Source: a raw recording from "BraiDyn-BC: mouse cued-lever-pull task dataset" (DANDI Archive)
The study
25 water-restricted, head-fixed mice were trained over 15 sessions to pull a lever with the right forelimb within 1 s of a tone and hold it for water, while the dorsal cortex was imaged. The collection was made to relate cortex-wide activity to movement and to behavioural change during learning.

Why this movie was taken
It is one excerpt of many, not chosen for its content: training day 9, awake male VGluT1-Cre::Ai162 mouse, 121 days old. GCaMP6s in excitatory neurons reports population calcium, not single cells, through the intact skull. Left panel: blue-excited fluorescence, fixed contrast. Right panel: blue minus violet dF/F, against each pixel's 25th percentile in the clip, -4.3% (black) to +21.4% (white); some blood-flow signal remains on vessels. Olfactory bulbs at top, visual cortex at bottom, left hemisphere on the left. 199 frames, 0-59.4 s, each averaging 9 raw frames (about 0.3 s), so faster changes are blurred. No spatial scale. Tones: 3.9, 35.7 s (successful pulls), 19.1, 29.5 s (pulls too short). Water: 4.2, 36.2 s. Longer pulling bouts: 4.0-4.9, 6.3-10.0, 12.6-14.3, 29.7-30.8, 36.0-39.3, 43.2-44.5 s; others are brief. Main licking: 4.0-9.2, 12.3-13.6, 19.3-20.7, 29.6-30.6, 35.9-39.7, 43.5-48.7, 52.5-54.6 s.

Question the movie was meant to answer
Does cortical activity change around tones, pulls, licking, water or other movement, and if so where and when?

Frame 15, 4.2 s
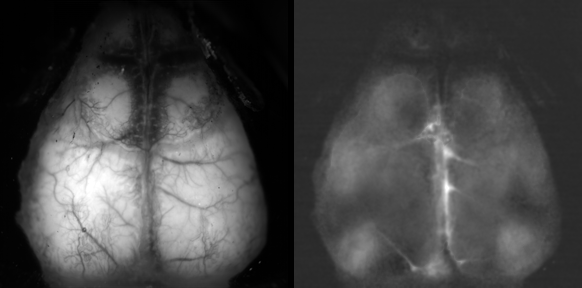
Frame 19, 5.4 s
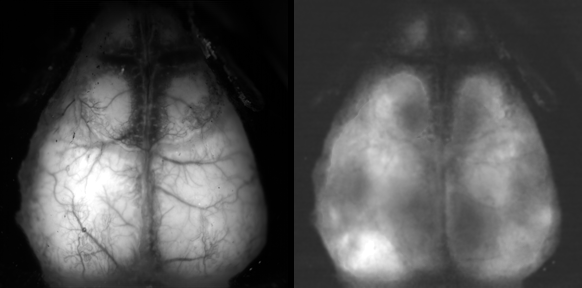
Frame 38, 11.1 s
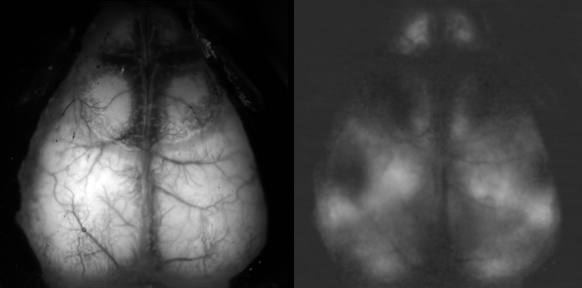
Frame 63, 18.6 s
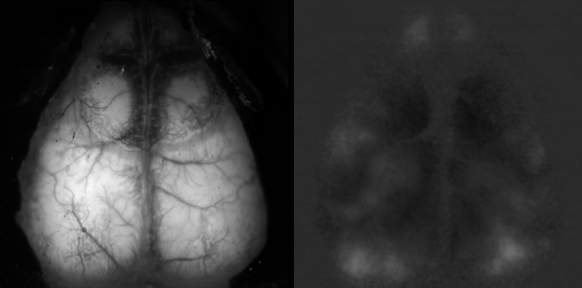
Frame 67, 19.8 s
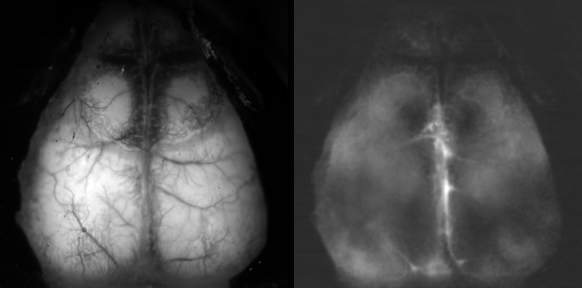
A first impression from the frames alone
One-frame sinus flash tracks bursts of lever effort and can appear slightly before the recorded pull. Frames show that the midline sinus and its vein junctions brighten within about one frame at 4.2, 19.5, 29.7, 36.0, 43.5, 52.5-53.1 and 58.5 s. The notes record onsets at 5.7 s for the 6.3 s pull, 24.9 s for the 25.0 s pull and 52.5 s for the 52.8 s pull. The flash fades during licking alone (5.1 s, 45.0 s), flares again with brief pulls (46.1, 48.1 s), and is absent in strong cortical events without a pull (24.6, 52.2 s). Established: haemoglobin absorbs both excitation and emission light, and large draining veins show an early haemoglobin fall in running mice (PMC11931294). Inference: bracing may change venous pressure or compress the sinus, so the signal might act as a readout of unrecorded effort. It also leaves a fast error in the blue-minus-violet correction, just where task alignment matters most. Axial or tilt motion of the brain is a serious alternative: bright and dark tracks run side by side, and a posterior stretch stays dark.

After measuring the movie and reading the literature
Midline vein brightens during pulling and licking bouts
When a mouse starts a bout of pulling and licking, the large vein along the middle of the brain abruptly looks brighter, probably because it briefly holds less blood; many lever pulls leave it unchanged and three lick-only events in another mouse brighten it, so it is not a simple gauge of lever effort.

Limits first: the files hold no raw violet, lever force, breathing, pressure or video, and the duration-matched test of licking within one session could not be run, because matched pulls with and without licks come from different days.

The superior sagittal sinus is the midline drain of the dorsal cortex. Blood absorbs excitation and emission light, so a sinus holding less blood looks brighter whatever neurons do (established). At 4.2 s sinus raw blue rises from 4 to 34% while flanking cortex moves from 2 to 8%; calculated violet rises to 19%, leaving about 15% in the corrected map. The pattern follows the sinus and vein mouths.

Motion was the serious alternative. Registration and sharpness together follow half of the time course, as anything tied to movement would. But the largest residual shifts come without flashes, warp and defocus explain only a tenth of the spatial pattern, and motion fitted on cortex predicts ~0.1% where 14-29% is seen. Displacement relative to the skull is not excluded.

The effort reading holds only in part. Here 10 of 11 pulls with licks flashed, but pulling and licking nearly always coincide. The supposed leads coincide with licking or fall within one frame. In the same mouse on day 15, 0 of 16 uncued pulls without licks flashed, eight of them lasting 0.3-1.2 s; the one lickless cued pull rose 10.5%. In VG1-GC#48, 3 of 3 lick-only events flashed, with body load also high. So a lever pull is neither sufficient nor, in that mouse, necessary.

Against a clean alternative: three lickless uncued pulls on day 13 flashed, longer pulls gave larger rises, most pulls with licks in VG1-GC#117 (7 of 12) and VG1-GC#85 (6 of 7) stayed at or below 3%, and 9 of 10 uncued pulls with licks flashed in mouse 61, so the cue is not required. I conclude only that a midline venous change accompanies some movement bouts, clearly in two of four mice; which behaviour drives it, and how, is untested.

The nearest paper opened, PMC11931294, reports a fast haemoglobin fall in sagittal-sinus draining veins at running onset. PMC4181491 reports dural constriction in running, and PMC12119086 suspects the sinus in GFP artefacts. New here is only the stationary pull/lick setting in corrected calcium maps. The source passages read do not mention it; the authors' ROI regression differs from this movie's subtraction, so the residual need not carry over. Nine-frame averaging sets the apparent 0.3 s onset; it cannot create the raw-blue rise. Raw blue and violet at 30 Hz, with load cell and video over all sessions, would settle it.

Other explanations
1) Rigid, tilt or focus motion as the main cause, ~7%. For: residual vertical shift correlates r=-0.53; sharpness r=-0.32; shifts+sharpness account for 52% of the time course, which may only mean both follow movement. The authors' rigid correction removed the original shifts. Against: residuals mostly <=0.06 px, larger shifts at 24.6 and 52.2 s (0.09, 0.16 px) without flash; shift+linear warp+defocus explains 8-12% of the midline pattern; cortex-fitted motion predicts ~0.1% against 14-29% seen. Sinus displacement relative to skull is not excluded.
2) Lever effort alone, ~10%; as one contributor ~40%. For: rise correlates with pull duration in four movies (rho 0.49-0.90, p<0.05) and the regression keeps duration. Against: 0 of 16 on day 15; 3 of 3 lick-only events in #48. Lever force unavailable.
3) Licking alone, ~20%. For: 3 of 3 in #48. Against: lickless cued pull (10.5%), three lickless day-13 pulls; sag during licking.
4) General body movement, ~30%. For: load rho 0.87, 0.52, 0.58 in mouse 61 and 0.75 in #117; lick-only events had high load. Against: load-high bins without fast flash (#117 at 20-22 s, load 3.6; plot); event-level load coefficient is negative. Load exists only as 2 s means.
5) Cued engagement. For: 7 of 7 cued pulls with licks and 1 of 1 without in mouse 61. Against: 9 of 10 uncued pulls with licks also flash, so the cue is not required.
6) Midline neuronal calcium as main cause, <3%: calculated violet and vessel shape argue against.

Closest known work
NEAREST: PMC11931294 (opened): fast HbT decrease in large veins draining to the sagittal sinus, and in meningeal veins, at locomotion onset; 2343 events, 40 head-fixed mice; size not scaled with locomotion. Same: vessel group, sign, early timing. Differs: running and absorption spectroscopy. Left as new: the same kind of event during stationary pull/lick bouts in corrected GCaMP maps, with many pulls lacking it.
PMC12119086 (opened): GFP controls show apparent fluorescence rises at locomotion onset; sagittal sinus suspected to contribute in ACC. Differs: two-photon, locomotion. PMC4181491 (opened): Gao & Drew abstract; most dural vessels constrict in locomotion (29 vessels, 11 mice). PMC8802326 (not opened): review on facial and body fidgeting as a driver of haemodynamic signals. Ten searches found no report of the sinus flash in lever or lick tasks; that is a limited search.

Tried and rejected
Motion models: do not reproduce the pattern. Saturation: <=0.11% of midline values. Flash-selected mask: repeated with dark-pixel ROI. Calculated violet: repeated with raw blue alone; medians with v without licks 14.4 v -5.3 (main), 14.8 v 1.2 (day 15), 11.6 v 2.7 (day 13), 4.3 v 1.2 (#117), 10.6 v 2.0 (#48), 2.2 v 2.0 (#85, no difference). The negative main values are three short pulls starting on a decaying signal. False-positive check at quiet times: 1 of 316. My earlier pooled duration-matched comparison is withdrawn as evidence for licking because session and licking coincide. Automatic tributary tracing failed and was not used. Missed tones without action in #48: median -0.5%, 6 events.
PROCESSING: averaging nine raw frames blurs the rise to ~0.3 s, so leads below one frame cannot be judged and a 'one-frame' onset is partly set by averaging. Plain subtraction creates the bright sinus in the right panel by leaving part of a larger blue change; it cannot create the raw-blue rise. Dim-pixel damping may inflate calculated violet. One-minute excerpts limit event counts.

